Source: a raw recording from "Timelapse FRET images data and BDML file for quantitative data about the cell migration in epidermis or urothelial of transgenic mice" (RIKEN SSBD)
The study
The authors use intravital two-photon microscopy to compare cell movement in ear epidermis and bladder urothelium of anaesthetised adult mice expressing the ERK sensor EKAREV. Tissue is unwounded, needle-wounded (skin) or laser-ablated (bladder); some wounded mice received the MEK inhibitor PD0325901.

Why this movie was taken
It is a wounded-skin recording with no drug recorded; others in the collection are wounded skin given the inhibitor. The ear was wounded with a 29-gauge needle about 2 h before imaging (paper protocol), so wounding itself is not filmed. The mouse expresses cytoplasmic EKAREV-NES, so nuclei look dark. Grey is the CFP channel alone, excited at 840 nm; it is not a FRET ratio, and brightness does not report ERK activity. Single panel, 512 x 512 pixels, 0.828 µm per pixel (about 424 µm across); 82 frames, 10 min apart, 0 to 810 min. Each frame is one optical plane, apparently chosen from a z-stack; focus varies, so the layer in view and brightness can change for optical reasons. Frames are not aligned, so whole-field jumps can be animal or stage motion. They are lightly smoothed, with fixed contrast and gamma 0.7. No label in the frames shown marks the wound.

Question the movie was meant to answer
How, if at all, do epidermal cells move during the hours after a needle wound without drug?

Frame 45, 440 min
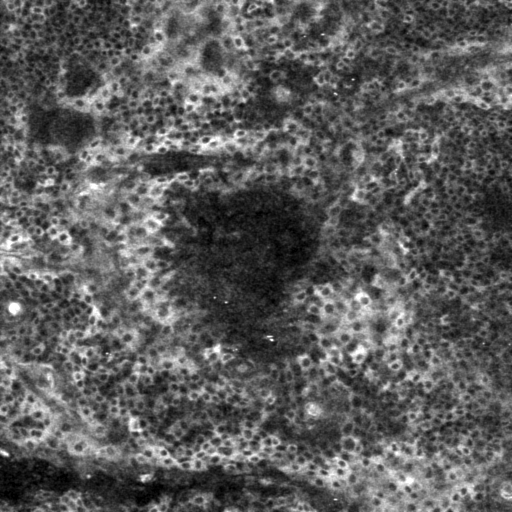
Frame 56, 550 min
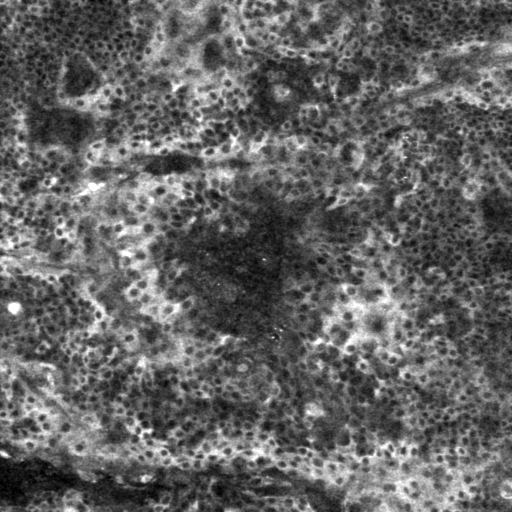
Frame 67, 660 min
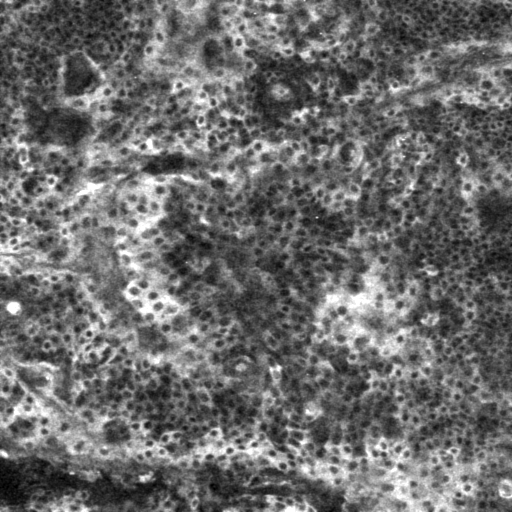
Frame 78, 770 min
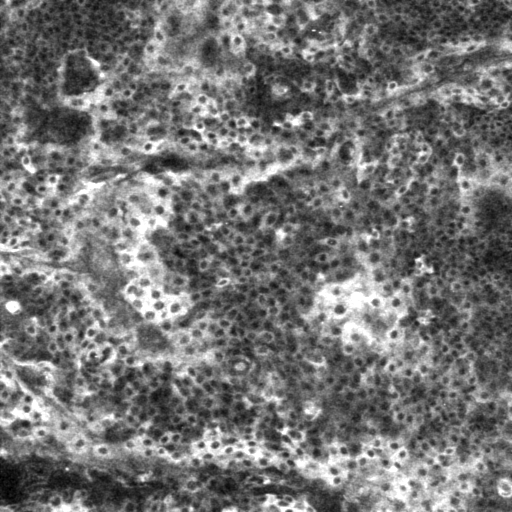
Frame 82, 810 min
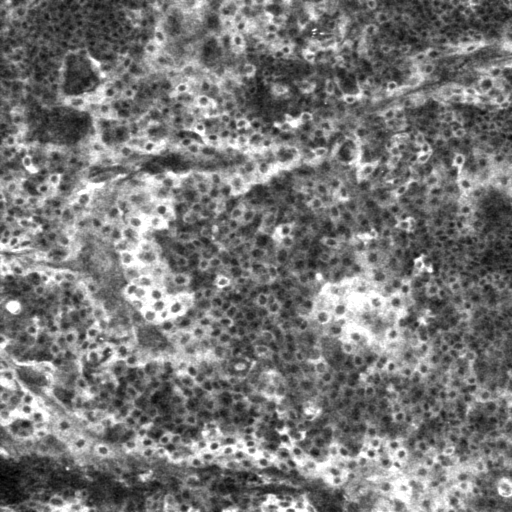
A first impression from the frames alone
Small cells cover the gap while clusters of large, bright cells stay apart, as if two epidermal layers move independently. Seen: large keratinocytes with bright EKAREV-NES cytoplasm stay roughly 100 µm apart, while small, dim, closely packed cells appear ahead of them and fill the space. The notes measured about 8 µm per hour for the small cells and 2 to 3 for the left large ones. Established: basal cells are smaller than suprabasal cells, and layers can migrate differently in other skin wounds. Inference: basal cells probably close first, passing beneath suprabasal cells that lag. A tilted or changing plane could mimic this.

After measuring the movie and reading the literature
Large bright cells do not clearly lag behind
As one mouse ear wound closes, small skin cells fill the gap while two patches of larger, brighter cells stay at its sides, but most of the large cells we could track (24 of 29 mid-closure, in two windows' middle one 19 of 24 that had matches) were no more than 1 µm per hour slower than small cells equally far from the wound edge, so separate movement of two layers is not shown.

First, what cannot be tested: each frame is a single plane, so velocities one above the other cannot be compared, and no marker identifies the layers. There is one untreated movie.

What is seen: small, closely packed keratinocytes fill the gap from about frame 45, while two patches of larger, brighter cells remain on the left and lower-right flanks, about 100 um apart. Area per nucleus is 223 um2 (17 nuclei) and 454 um2 (7) against 121 um2 in the centre, within or near published basal and suprabasal ranges.

Independent movement is not shown. Kymographs form one fan, from nearly static tissue to a fast edge, so speeds must be compared at equal edge distance on the same side. Matched that way, 0 of 18 comparisons gave a significant lag of the large cells; two showed them faster. With the frame-50 outline, 3 of 11 left and 2 of 9 right large cells in frames 55-68 were slower by over 1 um/h.

Some measurements point the other way. Matched only to the gap centre, left large cells look slow (1.8 against 5.0 um/h). In one edge-distance bin two left large cells moved at 3.4 against 7.7 um/h. At the left border small cells led in 7 of 9 cases in frames 69-82, by 1.56 um/h on average. But small cells alone in that sector show a step of 1.29 (9 cells), and in all six border tests the excess includes zero. A pasted frozen patch was recovered (0.12 against 6.57 um/h). A lag of 2 um/h would be found 84-90% of the time by the border test, 1 um/h only about half the time, so weak slip remains possible.

Excerpting could have produced the appearance. Frames are single planes picked from a stack, smoothed and gamma-adjusted. The patch sites held small cells at frame 1 and changed gradually, as did one area far from the wound. A plane shifting relative to uneven or thickening epidermis fits, but is inferred; flattening in place is a live alternative. My large-cell mask averages frames 74-82, so early labels are uncertain. Whole-field drift is small.

The three other movies received MEK inhibitor and stayed open: no replicate. In one, a large-cell area is nearly still, unmatched for distance. The nearest paper opened, PMC7723264, already reports basal cells moving under stationary suprabasal cells in back skin and cites both layers migrating in ear wounds. The likely source, Sano 2018, could not be opened.

Nothing new is established. The original z-stacks would decide the weak left-flank question.

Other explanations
R1. Basal cells slide beneath lagging suprabasal cells. For: cell size and brightness; raw left border step in 7 of 9 (69-82) and 8 of 11 (55-68) large cells; published in back-skin scratches (PMC7723264). Against: 0 of 18 matched comparisons show a lag; no border step beyond the local gradient in six. Slip of about 1 um/h could be missed, and vertical overlap is untestable here. About 15%.
R2. The same cells grow, flatten or gain sensor signal in place. For: 9 of 12 left-patch tracks reach back to frames 41-50; area per nucleus rises gradually. Against: tracks begin at frame 41, right patch only 2 of 6 reach frame 41; brightness also rises far from the wound. About 10%; can coexist.
R3. Whole-field drift or spliced frames. Against: drift under 4 px, no step in frame difference. Under 1%.
R4. Noise or mislabelled cells hide a real lag. The large-cell mask comes from frames 74-82 and is applied to earlier windows, so early labels are uncertain; saturation hides right-patch nuclei. Power is good only from 2 um/h.

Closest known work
Nearest: PMC7723264 (Bornes 2020), passages opened: back-skin scratch wounds by intravital imaging. Same: smaller basal (50-300 um2) and larger suprabasal cells (300-600 um2), speed falling with distance; it reports basal cells migrating under suprabasal cells that stay, the first reader's proposal. Differs: back skin, depth-resolved, about 16-24 h. It also reports that Park 2017 saw both layers migrate in full-thickness ear wounds, the organ imaged here; Park was not opened. Left as new: nothing established; only a possible weak left-flank slip in one ear wound.
PMC7383902 (review), passages opened: ERK waves drive epidermal followers.
PMC4337632 (Hiratsuka 2015), passages opened: basal and suprabasal planes separated, wound ERK waves; layer speeds not compared in passages read.
PMC8492311: search opening only.

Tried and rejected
Phase_cross_correlation failed, replaced by NCC. First tracker included noise inside the gap; replaced by a stricter one. Comparison by distance to the gap centre suggested a left lag (1.8 against 5.0 um/h); rejected because the edge is not circular and the lag vanishes when edge distance and angle are matched. The raw left border step was rejected as evidence of slip because small cells alone in that sector show a comparable step, but that control has only 6-9 cells. Edge distance uses a fixed gap outline; three outlines tried (frames 45, 50, 56); the gap is filled in the last window, so there it means distance from the former edge. Area per nucleus depends on detection in bright cytoplasm.

